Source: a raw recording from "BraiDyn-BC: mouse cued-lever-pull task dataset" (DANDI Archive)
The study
Water-restricted, head-fixed mice learned over 15 sessions to pull a lever with the right forelimb within 1 s of a tone and hold it for a water drop, while the whole dorsal cortex was imaged through the intact skull. Blue (calcium-sensitive) and violet (reference) excitation alternated.

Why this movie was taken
It is one of many recordings made to relate cortex-wide activity to movement and learning; nobody selected this clip, so it may be uneventful. Awake female VGluT1-Cre::Ai162 mouse, training day 10. GCaMP6s in excitatory neurons reports population calcium, not single cells. Left panel: blue-excited fluorescence. Right panel: blue minus violet dF/F against each pixel's 25th percentile in the clip, -7.6% (black) to +34.4% (white); some vessel signal remains. Olfactory bulbs top, visual cortex bottom, left hemisphere left. 199 frames, 0-59.4 s, nine raw frames averaged each (about 0.3 s); no scale. Tones with successful pulls: 3.9, 51.5 s; water: 4.1, 51.7 s. Pull bouts: 0.1-0.7, 4.1-8.6, 12.1-14.1, 16.3-17.2, 19.2-22.0, 24.2-25.3, 27.4-27.8, 29.6-33.6, 36.2-42.6, 46.2-47.4, 51.7, 52.8-57.0 s. Licking overlaps most bouts; body movement was also logged.

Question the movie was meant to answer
Where and when does cortical activity change, and how, if at all, does it relate to tones, pulls, licking, water and body movement?

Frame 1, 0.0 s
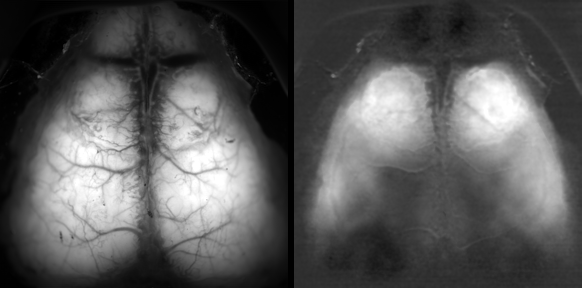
The dorsal cortex is already strongly active as the clip opens, in a frontal and lateral pattern shared by both hemispheres. Excitatory neurons here carry GCaMP6s, which brightens when spiking lets calcium into the cell; each patch of cortex pools thousands of cell bodies, dendrites and axons. Frontal motor areas plan and drive forelimb and tongue movements, more lateral somatosensory cortex receives touch and body-position signals from mouth and limbs, and posterior cortex handles vision. Callosal and thalamic loops link these areas, so activity often rises on both sides together. The experiment asks how this network engages around a tone, a right-forelimb pull, licking and water.

Calcium is now high in both frontal lobes and along the lateral margins, probably including orofacial and forelimb somatosensory cortex, while posterior medial and visual cortex stay near baseline. The peak lies in right anterolateral frontal cortex, not only opposite the pulling limb, so the right-forelimb command alone is a poor explanation; licking or other bilateral movement is a plausible one. No tone has sounded, and the first pull bout starts only at 0.1 s, within this averaged frame. Because GCaMP6s lags spiking and decays slowly, much of this signal probably began before the clip.

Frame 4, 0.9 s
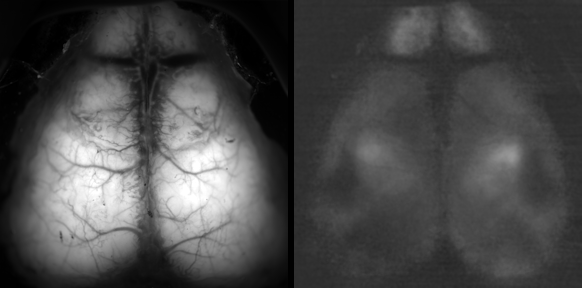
The frontal and lateral network switches off during the first pull bout while two smaller foci take over. Calcium in both frontal lobes and along the lateral margins falls by about 40% by 0.3 s, and the frontal signal is down to roughly a sixth of its opening level by 0.9 s. It therefore falls through the 0.1-0.7 s pull and does not look like a sustained forelimb command. A half-fall of about 0.4 s is quick but possible if spiking stops abruptly: transgenic GCaMP6s had half-decays of 0.36 ± 0.30 s in visually driven cells (PMC4177405). Raw fluorescence falls just as steeply, so the blood correction did not create this drop.

From about 0.6 s, paired mid-lateral patches stand out, stronger on the right, probably in limb or neighbouring somatosensory cortex. They outlast the pull's end, fitting sensory feedback from bilateral limb or body movement better than right-forelimb output alone. Both olfactory bulbs also brighten, perhaps as mitral and tufted cells respond to sniffing, though breathing was not given. No tone or water has occurred.

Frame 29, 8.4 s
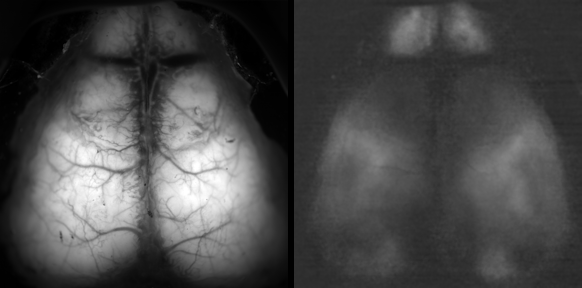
Excitatory activity across the cortex falls in the pause after the first pull, and visual cortex is then the first to activate, just as the tone sounds. Most areas are below baseline by 1.8-2.1 s, and by 3.3 s bilateral lateral somatosensory cortex is at the floor of the scale. Raw fluorescence drops there too, by about 5-7%, so reduced movement-related input is a better explanation than blood correction alone.

Visual cortex on both sides is still near baseline at 3.6 s, rises about 10% in the frame that spans the 3.9 s tone and the pull's first moment, and peaks near 22% at 4.2 s. That timing favours a response to the tone, or to arousal or small movements it triggers; in other mice, such movements explain much sound-evoked visual-cortex activity (PMC9905016). One trial cannot exclude the pull. Frontal cortex follows more weakly, peaking at 4.5-4.8 s, and the posterior response has faded by 6.0 s.

The mid-lateral foci strengthen from 6.3 s, first on the left, as right-forelimb feedback predicts, then more on the right by 7.2 s, so bilateral body feedback joins in. At 8.4 s, activity remains spread through lateral somatosensory cortex but is waning. The olfactory bulbs, dark at 3.3 s, are bright at 6.0 and 8.4 s, so they do not simply follow cortex.

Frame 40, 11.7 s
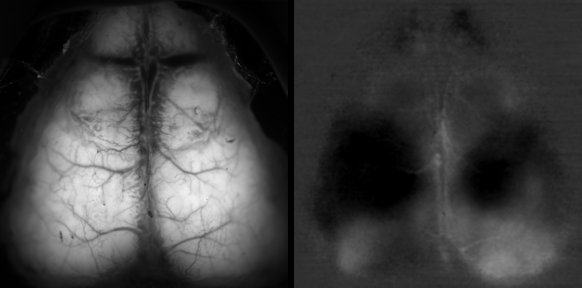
Somatosensory cortex quiets on both sides once the lever bout ends at 8.6 s, and posterior cortex then activates on its own during the pause. The mid-lateral signal weakens by 9.0 s, drops below baseline by 9.6 s and forms paired troughs by 10.2 s. Loss of movement-related input probably starts this, since raw fluorescence also falls by about 3%. But the medial cores look twice as deep after correction, because the reference signal rises there by about 4%, and by 11.1 s raw fluorescence is back near baseline while the corrected trough remains. Much of it is therefore made by subtraction, more consistent with falling than rising blood absorption. The midline sinus and its tributaries stand out too.

By 11.1 s visual cortex rises on the right, and by 11.7 s it is strong there and weaker on the left. With no tone, water or pull bout then, these cannot be its immediate triggers, so the 4.2 s visual burst need not have been specific to tone or reward. Arousal, visual input or unlisted movement remains possible. As it rises, the left somatosensory trough deepens and broadens, in raw fluorescence as well. The olfactory bulbs stay bright to 9.6 s, then fall below baseline, outlasting the somatosensory signal.

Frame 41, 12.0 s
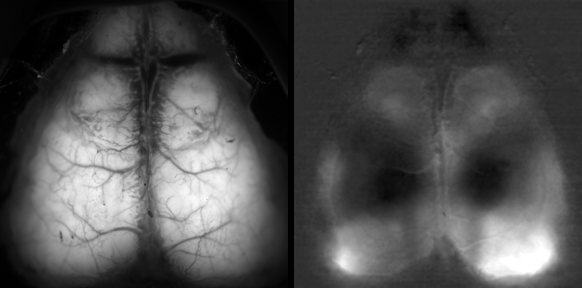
The cortex moves from a posterior event into a broader state of activation around the onset of the 12.1 s pull bout. Excitatory neurons in right visual cortex drive calcium to the top of the scale within about 0.3 s, while the left response peaks in a smaller posterolateral focus. So rapid a rise, with a fairly sharp medial edge and full strength in raw fluorescence, fits spiking in mapped visual areas, not blood-volume change. It began around 11.1 s, about 1 s before the pull, so lever movement cannot have started it. Rising arousal, visual input or earlier body movement are candidates, and its asymmetry argues against arousal alone.

Both frontal lobes and the lateral margins now join in, without a clear bias to the left hemisphere that drives the right forelimb. This may reflect preparation, licking or general movement; lick contacts begin with the pull at 12.1 s. The somatosensory troughs shrink to more medial cores. Raw fluorescence in those cores is already 2-3% above baseline, so the remaining darkness reflects a raised reference signal rather than silent cortex. The olfactory bulbs stay low.

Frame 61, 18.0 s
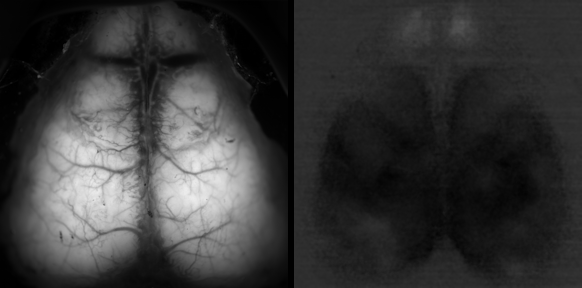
Cortical activity now rises and falls with the lever bouts, twice over. By 12.9 s, in the first bout, excitatory neurons are active in a frontal-to-lateral band on both sides, slightly stronger on the right, again pointing to orofacial or general movement. By 14.1 s, activity is more diffuse, with mid-lateral foci slightly stronger on the left. In the pause, calcium falls below baseline posteriorly by 15.0 s while small lateral foci persist, perhaps from whisker or face input; paired somatosensory troughs follow by 15.9 s. Raw fluorescence falls there too, by about 4%, with a raised reference signal supplying the rest of the depth. The next bout partly refills them by 17.1 s. The left focus leads the right from about 16.5 to 17.7 s, as expected of right-forelimb feedback. By 18.0 s, both hemispheres are low again, probably from reduced movement-related drive.

Right visual cortex falls from its 12.0 s peak to about a quarter by 12.9 s, halving in about 0.5 s. That is within reach of GCaMP6s clearance after spiking stops (PMC4177405). The olfactory bulbs again outlast cortical activity, bright at 15.0 s and dark only at 15.9 s.

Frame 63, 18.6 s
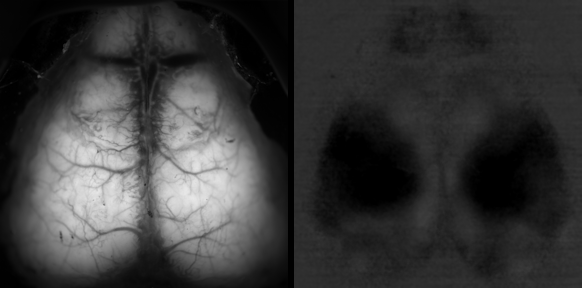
Excitatory activity across the cortex now splits: lateral somatosensory areas sink further in the pause between bouts, while cortex beside the midline recovers. The diffuse low of 18.0 s condenses by 18.3 s into paired mid-lateral troughs whose cores are already at the floor of the scale, and they broaden slightly by 18.6 s. Over the same interval, strips flanking the midline, probably medial motor and retrosplenial cortex, return toward baseline. These opposite changes argue against a single brain-wide drop in arousal or brightness.

The trough comes about 1.1-1.4 s after the bout ended at 17.2 s, close to the 1.6-1.8 s lag after the two longer bouts. Raw fluorescence falls here by about 5-7%, with only 1-2% from the reference signal, so loss of movement-related input explains this trough better than blood correction, unlike the partly subtracted one of 10.2-12.0 s. The olfactory bulbs again dim late, below baseline by 18.6 s, after the paired troughs form; a change in sniffing could link them, since the bulb signal is also almost entirely in raw fluorescence.

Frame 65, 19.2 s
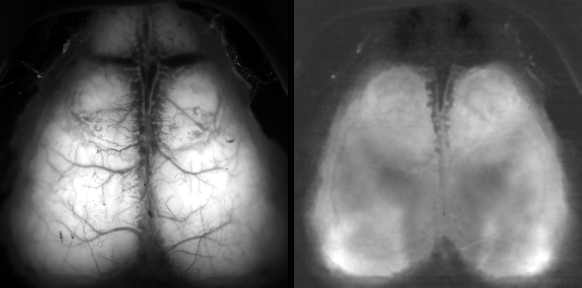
Excitatory neurons across nearly the whole dorsal cortex activate together just as the next pull bout begins at 19.2 s. By 18.9 s, before that onset, calcium is already rising in both frontal lobes, the lateral margins and, more weakly, posterior cortex. By 19.2 s most areas are well above baseline, and visual cortex peaks along both posterolateral margins. With no tone or water nearby, and no clear left frontal bias, this fits rising arousal, preparation or early general movement better than a right-forelimb command alone.

The cortex was similarly engaged at the 12.1 s bout, but then visual cortex led by about a second; here frontal cortex rises as early and posterior cortex overtakes it. The somatosensory troughs again fill from their flanks, leaving medial cores as relative dips; at 18.9 s raw fluorescence there is already above baseline, so a 3% higher reference signal accounts for those dips. Raw fluorescence brightens by more than 20% in frontal and visual cortex while the olfactory bulbs stay dark, arguing against uniform brightening. Faint outlines outside the brain brighten without any measurable shift of the brain, so they are probably scattered fluorescence rather than movement.

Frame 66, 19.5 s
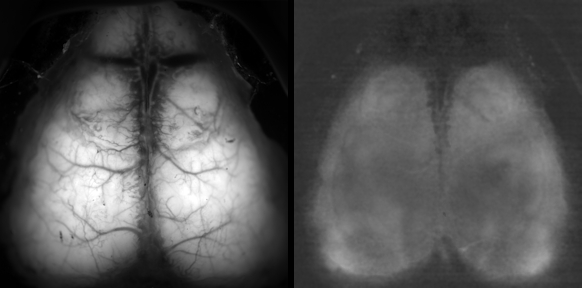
The cortex-wide activation proves brief: it fades on both sides within 0.3 s, just after the pull bout begins and long before that bout ends at 22.0 s. Excitatory neurons therefore do not hold this state through the lever movement, which fits a transient linked to movement onset or arousal better than a sustained forelimb command.

Calcium signal falls by roughly half in frontal and visual cortex, but most areas stay modestly above baseline. The posterolateral visual margins and lateral edges remain strongest, while somatosensory cortex is again relatively low, more clearly on the right. The olfactory bulbs move the opposite way, recovering toward baseline, so this is not uniform dimming.

The fall is fast but close to the half-decay of about 0.4 s reported for transgenic GCaMP6s (PMC4177405), so spiking probably stopped almost as soon as it peaked. Raw fluorescence shows the same rise and fall while the reference signal changes by only about 1-2% in frontal and visual cortex, so the event is not mainly a blood or movement signal.

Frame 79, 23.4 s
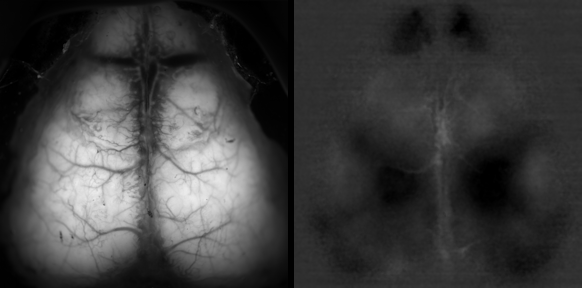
Excitatory activity passes from the brief cortex-wide event to paired mid-lateral patches during the lever bout, and those patches become troughs after it ends at 22.0 s. By 20.7 s these patches, probably limb somatosensory cortex, are active on both sides but about twice as strong on the left, as in the 16.3 s bout. This fits right-forelimb feedback added to bilateral body input; the load sensor also averaged 2.1 times the session mean over 20-22 s, against 0.6 over 18-20 s. Frontal cortex instead drops below baseline by 21.0-21.6 s, so it again shows no sustained pull command, while small paired foci appear in medial visual cortex.

By 22.8 s the mid-lateral areas are below baseline, while left visual cortex and a left lateral strip, perhaps whisker or face cortex, are active; both have faded by 23.4 s. Midline vessels stand out from 21.0 s, well before the troughs. Raw fluorescence in the medial troughs falls by only about 3% at 23.4 s, and a raised reference signal supplies the larger share of their depth, so here blood correction matters more than at 18.6 s. The right trough is larger although the left was more active, so it is not a simple echo of local spiking. The olfactory bulbs, bright from 20.1 to 22.2 s, are deeply low by 23.4 s.

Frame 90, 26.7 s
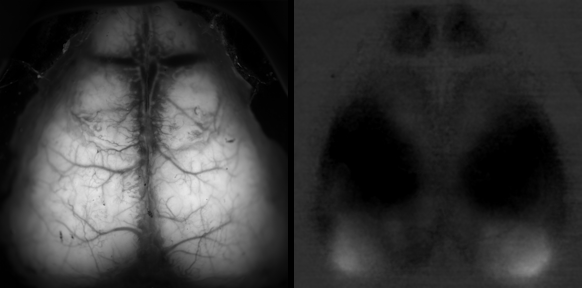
Excitatory neurons run through a compact cycle around the 24.2-25.3 s lever bout: activation, quieting, then a split between somatosensory and visual cortex. Paired medial frontal patches, probably motor cortex, rise by 24.0 s, just before the pull, fitting preparation or arousal. By 24.6 s, frontal, lateral and especially posterior visual cortex are active, and the somatosensory troughs have nearly filled. By 25.2 s activity is diffuse, with a slightly stronger left mid-lateral focus, again consistent with right-forelimb feedback.

Cortex falls mostly below baseline by 26.1 s. By 26.7 s, 1.4 s after the bout, the paired troughs return, larger than at 23.4 s despite a shorter bout and only modest preceding activity. Raw fluorescence falls by about 6-8% here with almost no reference change, and midline vessels are faint, so this trough mostly reports less calcium, probably from reduced drive or active inhibition, rather than blood. Visual cortex meanwhile brightens on both sides, stronger on the right, 0.7 s before the next pull. As at 11.7 s, no tone or water accompanies it, so arousal, visual input or unlisted movement remain candidates. The olfactory bulbs brighten at 25.5 s and are low again by 26.7 s.

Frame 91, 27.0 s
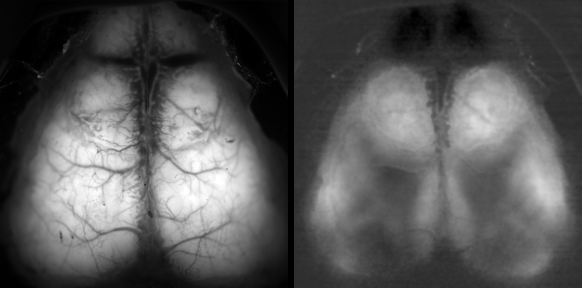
Excitatory activity spreads within about 0.3 s from visual cortex into a frontal, lateral and midline network, just before the 27.4 s pull. Calcium rises sharply across both frontal lobes, in strips beside the midline that are probably retrosplenial cortex, and along the lateral margins, perhaps whisker or face cortex. The posterolateral visual foci hold at about their 26.7 s level and are simply outshone. Because the lever has not moved, the first lick contact comes only at 27.4 s, and no tone or water is near, preparation, arousal or an unlogged movement could be responsible; the slightly stronger right side again argues against a right-forelimb command alone.

As at 12.1 s, visual activation comes first and frontal cortex is added to it, rather than replacing it at once. The somatosensory troughs refill to above baseline, least in their medial cores. The olfactory bulbs stay deeply low, so cortex is not simply brightening uniformly. Raw fluorescence rises by a similar amount and the brain does not shift measurably, so blood correction or head movement does not account for the jump.

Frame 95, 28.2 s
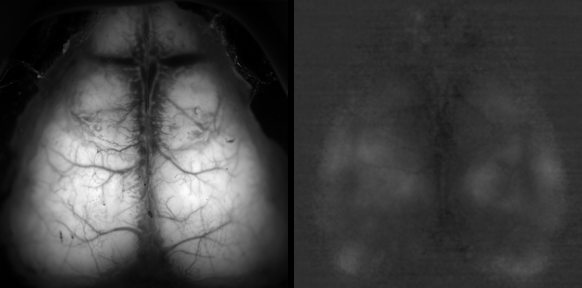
Excitatory activity hands over from frontal motor cortex to somatosensory cortex across the brief 27.4-27.8 s pull, much as around the first short bout. Frontal and midline calcium is already falling by 27.3 s, before the lever moves, as the visual foci also wane; frontal signal then halves by 27.6 s and is near baseline by 28.2 s. The frontal surge therefore fits preparation or arousal better than a sustained pull command. The load sensor averaged only half the session mean over 26-28 s, so a large body movement is a less likely source. Its half-fall of about 0.5 s suits transgenic GCaMP6s clearance (PMC4177405).

The lateral margins, perhaps whisker or face cortex, stay active longer, especially on the right. From 27.9 s, small foci emerge within the former trough cores, probably limb and trunk maps, and sharpen after the pull ends. The anterior focus is stronger on the left, as expected of right-forelimb feedback, while the more medial, posterior one is well developed on both sides, suggesting wider body movement. Posterolateral visual foci persist weakly. The olfactory bulbs recover to about baseline as cortex quiets, again moving oppositely.

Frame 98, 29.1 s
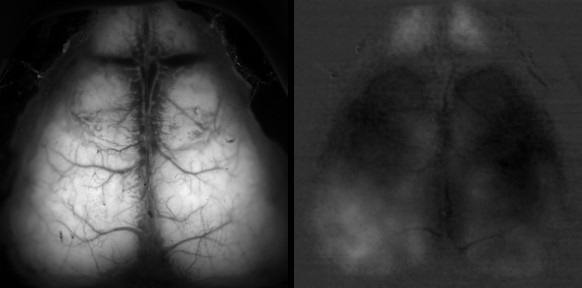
Excitatory activity drains from the front of the cortex backward in the pause after the 27.8 s pull ending, while left posterior cortex takes over. At 28.5 s the paired posteromedial foci, probably hindlimb or trunk somatosensory cortex, sharpen on both sides even as frontal calcium slips below baseline. This outlasts the pull by 0.7 s and fits a posture or hindlimb movement better than right-forelimb feedback. The foci then weaken and are nearly gone by 29.1 s.

Frontal and anterolateral somatosensory cortex form broad troughs by 29.1 s, deeper on the right. This lag of about 1.3 s resembles earlier pauses, but the troughs now include frontal cortex. Reduced drive is likely; raw somatosensory fluorescence falls by about 5-8%, even more than the corrected signal, so blood absorption adds to the raw dimming but the correction did not create the trough.

Left visual and neighbouring cortex brighten broadly by 28.8 s, then narrow to posterolateral and small medial foci, with only weak right activity. Since the stronger side varies between pauses, arousal alone explains this poorly. The olfactory bulbs brighten as the troughs form, so the two need not dim together as at 18.6 s.

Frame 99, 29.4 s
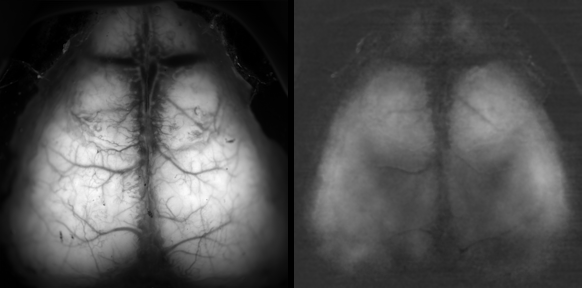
Excitatory neurons in frontal and lateral cortex swing from trough to strong activation within about 0.3 s, around the start of the 29.6 s pull bout. Calcium rises across both frontal lobes, probably motor cortex, and along both lateral margins, perhaps whisker or face cortex. The right side is slightly stronger, so right-forelimb output alone again explains little. Averaging may include the pull's onset, so preparation, arousal or early body movement remain possible; the first lick contact comes only at 29.8 s, and no tone or water is near.

As at 27.0 s, posterior activity came first: the left visual foci no longer dominate, and medial posterior cortex rises only slightly. This is therefore narrower than the cortex-wide event at 19.2 s. The deepest part of the right somatosensory trough lags as a relative dip, probably from weaker recruitment. The olfactory bulbs dim as cortex rises, arguing against uniform brightening. Outlines outside the brain brighten without a measurable shift of the brain, so they are probably scattered fluorescence rather than movement.

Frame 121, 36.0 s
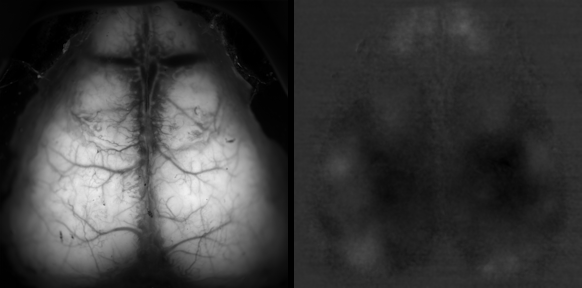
Excitatory neurons hand over from a brief frontal-lateral peak to limb and trunk somatosensory cortex during this lever bout, and then quiet after it ends at 33.6 s. The frontal rise peaks at 29.7 s and is back near baseline by 30.6 s, replaced by paired mid-lateral and posteromedial patches. The mid-lateral part nearly drops out at 30.9 s, then both rebuild and peak on both sides at 32.1-32.4 s, and they are weaker but still present at 33.9 s. The load sensor averaged 1.9 and 2.6 times the session mean over 30-32 and 32-34 s, while lick contacts stop at 31.0 s, so bilateral body feedback explains the peak better than licking, with no consistent left lead for the right forelimb. Lateral frontal cortex dips below baseline late in the bout.

Far-lateral cortex, perhaps whisker or face areas, behaves oppositely: it is low at 33.9 s, but becomes small active foci by 34.8 s as the limb territory empties. Posterolateral patches brighten briefly on both sides at 35.4 s. Moderate paired troughs form by 36.0 s, shallower than in earlier pauses, with weak visual foci remaining. The olfactory bulbs brighten strongly at 32.7-33.9 s, perhaps with sniffing, drop near baseline by 34.8 s, rebound at 35.4-35.7 s and are falling again by 36.0 s.

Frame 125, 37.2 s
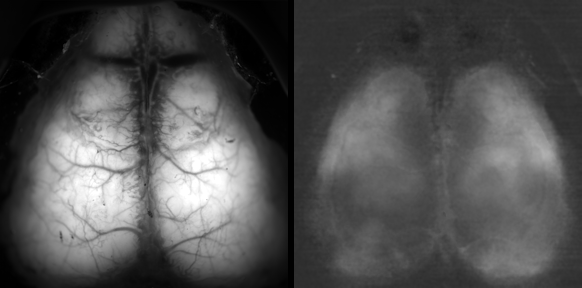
Excitatory neurons build up activity over about a second after the 36.2 s lever-bout onset, unlike several earlier bouts in which cortex rose before the pull. By 36.3 s the troughs are only shallower; by 36.6 s frontal and lateral cortex are rising on both sides, and by 37.2 s the signal peaks in right anterolateral and mid-lateral cortex, with visual cortex also stronger on the right. This gradual build-up suits GCaMP6s and feedback from limb, face or body movement, and it coincides with lick contacts at 36.4-37.1 s; the right bias again argues against right-forelimb output alone, and no tone or water is near.

Part of the former right trough is now among the most active areas, probably limb somatosensory cortex. The left far-lateral focus instead vanishes by 36.3 s and becomes a relative dip, suggesting a switch in sensory drive. Midline sinus and veins stand out sharply at 36.9 s, so blood signal contributes on the vessels. The olfactory bulbs plunge by 36.3 s, before cortex rises strongly. Raw fluorescence falls almost as much, so this is not a product of blood correction; the drop is about as fast as the quickest cortical falls and suggests that their drive stopped abruptly.

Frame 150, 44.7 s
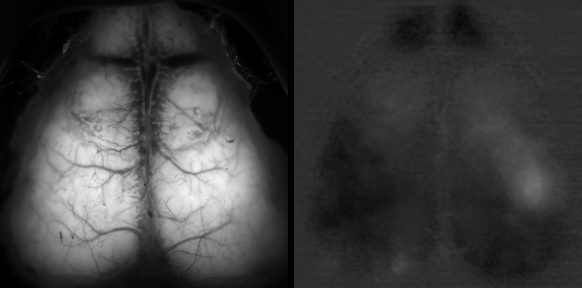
Excitatory neurons in somatosensory and visual cortex stay active on both sides through most of this long lever bout, then the hemispheres part ways after it ends at 42.6 s. Frontal calcium is low by 38.4 s, so again no sustained pull command appears, while mid-lateral patches persist to 42.3 s, fitting continuing limb and body feedback. Midline vessels fade at 40.8 s while those patches stay strong, so the cortical signal does not simply follow the large veins.

By 43.5 s most areas are near baseline, leaving a right lateral focus and left visual cortex. By 44.7 s the right focus remains, probably in whisker cortex, with a weaker band reaching frontal cortex, while left lateral cortex forms a trough and right visual cortex is also low. Left-whisker or face input could drive this, possibly engaging linked motor cortex. Earlier troughs were mostly paired, so a purely global quieting or blood change cannot explain this one. The olfactory bulbs stay bright through 42.3 s, then fall well below baseline.

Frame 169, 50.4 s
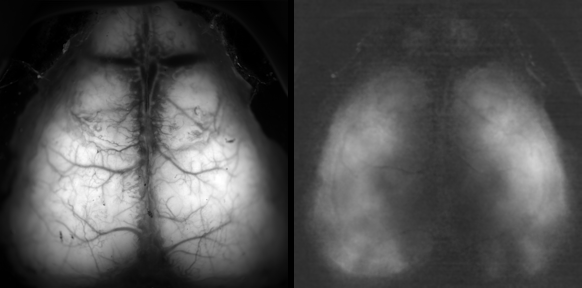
Excitatory neurons in frontal and lateral cortex activate strongly without the lever: activity builds from about 49.5 s, and by 50.4 s both hemispheres are bright, 3 s after the last bout and 1.1 s before the next tone. That tone, its pull and its water therefore cannot be triggers, and no lick contact is logged before 51.0 s. Whisking, body movement, arousal or preparation to lick could be, and the right lateral peak again suggests more than forelimb output. Medial cortex stays near baseline, arguing against uniform brightening. Faint outlines outside the brain appear without a measurable shift of the brain, so they are probably scattered fluorescence.

Earlier, the far-lateral focus appears on the left at 45.6 s as the right one fades, supporting side-specific whisker or face input rather than a lasting hemispheric difference. The 46.2-47.4 s bout then brings broad frontal, lateral and visual activity, with posterior midline vessels adding blood signal. By 48.6 s frontal cortex is below baseline, while weak paired posteromedial foci, perhaps trunk or hindlimb cortex, remain. The olfactory bulbs, deeply low through 46.5 s, rise with cortex late in the bout, are still bright at 48.6-49.5 s and fade as cortex surges, so their relation to cortex is not fixed.

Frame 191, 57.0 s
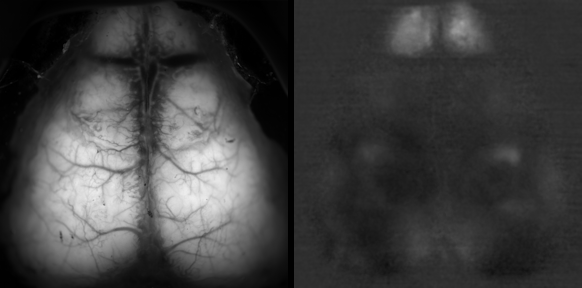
Excitatory neurons in frontal, lateral and mid-lateral cortex reach the strongest activation of the clip so far before the second tone, and left mid-lateral cortex, probably the forelimb somatosensory area, then becomes the most persistent active site. The surge peaks at 51.0-51.3 s, above 30% on both sides and off the top of the scale, together with brief lick contacts at 51.0-51.2 s. It is already declining by 51.6 s, so the 51.5 s tone, the 51.7 s pull and the water arrive on its falling phase and add no separate peak. Visual cortex does not burst at this tone as it did at 4.2 s, so that posterior response is not a fixed signature of the trial.

A second, smaller surge peaks at 53.1 s, after licking resumes at 52.3 s and pulling at 52.8 s; the midline sinus shines out at 52.5 s, indicating strong blood signal. The left focus then sharpens and holds through 54.9-55.5 s, nearly twice the right, as frontal cortex returns near baseline. This is the clearest match yet to right-forelimb feedback, although paired posteromedial patches suggest wider body input. Activity wanes by 55.8 s, and surrounding cortex is below baseline by 57.0 s, as the bout ends, leaving a small right focus. Quieting therefore need not wait for the lever to stop. The olfactory bulbs are bright with cortex at 51.6 s and without it at 57.0 s, so they are neither locked nor simply opposed to it.

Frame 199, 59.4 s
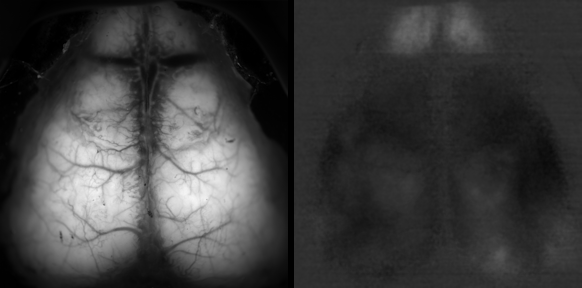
Excitatory neurons make a weak, brief return after the lever bout ends at 57.0 s, then much of the cortex falls below baseline as the clip closes, so the waning I noted at 57.0 s was not yet the final quieting. By 57.9 s calcium has partly recovered in paired mid-lateral patches, broader on the left, and in a small left posterolateral focus. With the lever at rest, residual limb, whisker or body movement is a likelier source than pulling.

By 58.8 s lateral and frontal cortex form troughs, deepest along the right side, where a small dip already existed at 57.9 s. The delay of about 1.8 s after the bout resembles earlier pauses, and the load sensor averages only 0.6 of the session mean over the last 2 s, but weak posteromedial patches persist, so quieting is not uniform. The midline sinus and veins turn dark at 57.9-58.5 s. Mid-lateral raw fluorescence falls about 6-7%, more than the corrected signal, so blood absorption adds to the raw dimming but the correction does not create the trough. A small right visual focus appears by 59.1 s without tone or water, again favouring arousal, visual input or unlisted movement. The olfactory bulbs dim only slightly, further separating them from cortex.

